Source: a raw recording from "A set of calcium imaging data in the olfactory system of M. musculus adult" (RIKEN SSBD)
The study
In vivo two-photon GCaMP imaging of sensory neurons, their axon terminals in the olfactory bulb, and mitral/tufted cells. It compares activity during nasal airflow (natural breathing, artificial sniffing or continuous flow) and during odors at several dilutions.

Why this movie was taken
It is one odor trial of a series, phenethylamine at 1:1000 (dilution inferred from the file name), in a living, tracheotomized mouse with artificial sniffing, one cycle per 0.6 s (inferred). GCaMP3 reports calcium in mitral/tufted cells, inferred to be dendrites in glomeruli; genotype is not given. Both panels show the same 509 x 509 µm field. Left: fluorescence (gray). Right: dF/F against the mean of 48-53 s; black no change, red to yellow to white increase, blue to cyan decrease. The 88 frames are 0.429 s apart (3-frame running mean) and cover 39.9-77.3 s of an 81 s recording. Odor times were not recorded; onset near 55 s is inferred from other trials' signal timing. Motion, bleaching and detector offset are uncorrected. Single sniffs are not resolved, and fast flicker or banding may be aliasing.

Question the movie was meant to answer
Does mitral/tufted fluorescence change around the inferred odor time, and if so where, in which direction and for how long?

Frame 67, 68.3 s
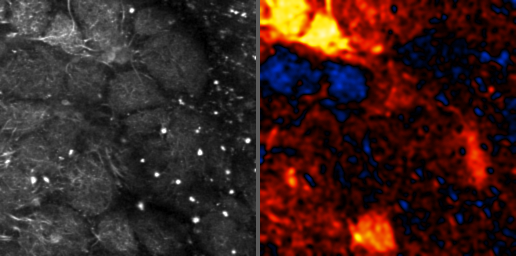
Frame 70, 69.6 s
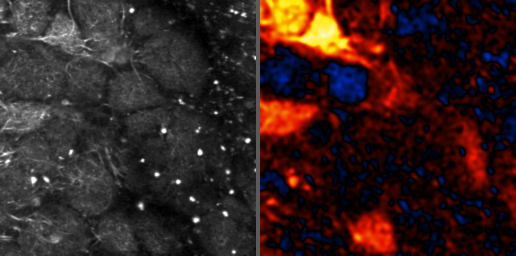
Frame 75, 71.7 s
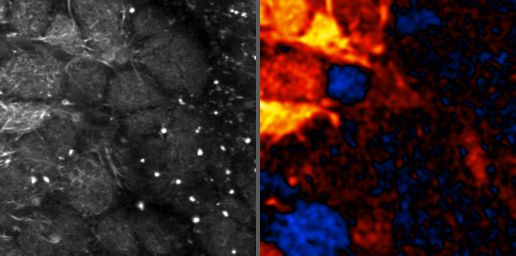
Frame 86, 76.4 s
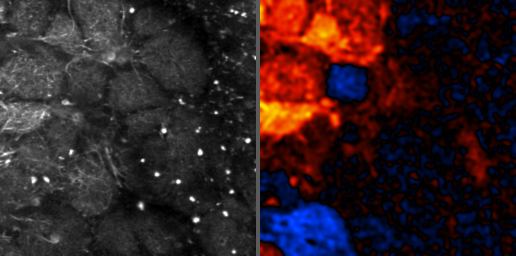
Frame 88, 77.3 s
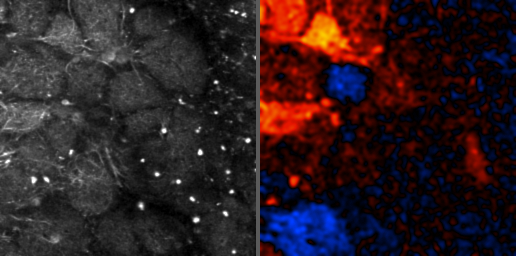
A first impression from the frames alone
A glomerulus that had adapted almost to rest during the odor switches back on strongly within about one frame of odor offset. Seen: this glomerulus responds early, loses about 70% of its rise by 59.7 s, and sits about 4% above rest at 68.3 s. It then rises to 23% at 68.7 s and about 40% at 69.6 s, stays strong for seconds, and is at 34% at 77.3 s. The rise stops at the glomerular border. The notes report nearly the same timing in two repeat trials. Established: post-odor responses occur in mouse mitral/tufted cells and their mechanism is unsettled. Inference: an immediate large return of excitation suggests that the in-odor decline was at least partly masking (inhibition or receptor antagonism), because simple loss of drive would not predict it. A true off-response in the sensory axons remains possible.

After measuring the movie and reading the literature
A glomerulus responds at odor start and end
In three of three trials in one mouse, a patch of output-neuron dendrites in the smell center brightened at the inferred start of an odor, faded to about a third of its peak, fell to rest as neighbouring patches switched off, and then brightened again for many seconds.

What is missing comes first. There is no blank trial, valve or concentration trace, dilution series or sensory-axon movie, and odor times are inferred. The response is seen; its cause is untested.

Glomeruli are the bulb's input stations, where the dendrites of mitral/tufted cells collect signals bound for the cortex. In this mouse most of the field brightens at inferred odor onset, near 55.6-55.9 s, and two fast glomeruli lose half their signal at 67.7-68.0 s, taken as offset. A fibre-rich glomerulus at the left edge behaves differently in three of three trials: it peaks at 106-136%, settles at 32-34%, reaches 1-8% as its neighbours switch off, then rises to a mean of 82-84%. The same fibres light up both times, with 103-108% of their resting contrast in the rebound. The three movies are separate recordings, as their noise is uncorrelated, but one mouse, field and dilution.

The return is not field-wide. Two of 12 regions show it, this one and the large glomerulus above, and the same 20 of 256 tiles pass in each movie against none in a pre-odor window. Drift, spill and frame averaging do not explain it: drift stays up to 0.4 pixel, the tissue below is at 8-11% during the rebound, and a blurred step would rise in at most two frames rather than four or five.

Several measurements narrow the original claim. The return is not complete in one frame: it is first clear at 68.7-69.5 s and peaks near 73 s. The glomerulus does not go silent during the odor: in-focus tests leave about a quarter to two-fifths of the signal, and the subtraction that suggested silence was invalid. The dip slightly below rest in the fibre pattern is uncertain, because two trials drifted before odor.

Long-lasting exhaustion of the output cells is an unlikely cause of the fade, since they recover without a new stimulus. Release from inhibition, as the first reader proposed, is possible and has been proposed for such responses, but it predicts a direct rise, and here the signal falls first. Slow washout is about as likely: a neighbour does not step down at offset, and many output glomeruli respond less at high concentration. Reversible adaptation and an off-response in the sensory axons also remain.

The source paper was not found. The nearest known work counted 28 of 500 output measurements with both on and off responses. This is a clean, repeated example of a known kind in one mouse.

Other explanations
B. Release of inhibition or rebound of mitral/tufted cells at offset, about 40%. For: two fast glomeruli reach half-fall 1.1-1.7 s before the half-rise; the upper glomerulus goes below rest (-11, -11, -6%; baseline SD 1.8-2.4) and then rebounds to about +30%; PMC13066794 proposes this mechanism. Against: signal falls before it rises, while pure unmasking predicts a direct rise; growth to about 73 s is long for simple disinhibition.
C. Off-response or rebound in the sensory neurons, including antagonism ending, about 12%. No axon data here. Against: PMC8474650 did not see the complex dynamics in input measurements. For: PMC8059884 finds most calcium suppression mirrored in glutamate input.
D. Airflow or pressure transient at valve closing, about 6%. No blank trial to exclude it. Against: artificial sniffing (inferred), only 2 of 12 regions, duration of seconds.
E. Motion, focus, bleaching, display or neighbour spill, about 1-2%. Against: drift up to 0.4 px, fibre pattern, strip below at 8-11% during the rebound.
F. Irreversible or long-lasting fatigue of the mitral/tufted cells as the whole cause of the fade: disfavoured, since the same fibres recover without an inferred new stimulus. Fast reversible adaptation of the sensory input is not excluded.

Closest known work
PMC8474650 (opened), nearest: two-photon glomerular output in mouse; 28 of 500 measurements had both an on and an off response, 2 of 500 an off response only; complex dynamics not seen in input. The text cites Extended Data Fig. 3-1B,C for the on-and-off type. Same: one glomerulus doing both. Left as new here: only the example with phenethylamine, the fall to rest between the two responses, and its timing against neighbours; these may also be in figures I could not see.
PMC13066794 (opened): mitral/tufted glomeruli in Thy1-GCaMP6f mice; long OFF responses anticorrelated with ON responses, and rebound after suppression. Differs: ON and OFF ensembles nearly exclusive.
PMC4219419 (opened): occasional off responses in mitral cells, none in almost 1000 external-tufted cell-odor pairs.
PMC11908152 (opened): non-monotonic concentration responses; no offset result in passages read.
PMC6056506 (opened): TAAR sensitivity to phenylethylamine; no offset result in passages read.
PMC8059884 (opened): glutamate input dynamics; includes prolonged increases after odor offset.
PMC3610170 (opened): apparent offset responses with sniff bursts in awake mice.
PMC7335155 (opened): mixture antagonism; no offset result in passages read.

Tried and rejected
WITHDRAWN from my first draft: 'nearly silent during the odor'. It rested on subtracting a strip just below, but that strip belongs to other responding tissue: at frame 41, when the glomerulus is plainly active (92, 98, 87%), the difference is already about zero (1, 0, -9%). The strip over-subtracts. Both in-focus tests leave about a quarter to two-fifths of the signal.
COULD 3-FRAME AVERAGING OR THE EXCERPT MAKE IT? Averaging blurs times by about half a second and spreads a step over at most 2 frames from 10 to 90%; the rise takes 4, 5 and 4 frames. A positive running mean cannot create a dip followed by a rise. It may blunt the dip and hides the exact order. The excerpt ends at 77.3 s, so the end of the rebound is not seen. It is one optical plane, so the depth extent is unknown.
Motion and neighbour spill: rejected as cause of the rebound.
Clock versus odor: movie 8 has a half-rise about 0.5 s later; one region (the tissue below, movie 7) has half-fall at 67.1 s against 67.9 s in the others, and two slow ones scatter over 67.6-69.2 s. The jitter cannot separate them.
A check failed on an index and was rerun as a check.

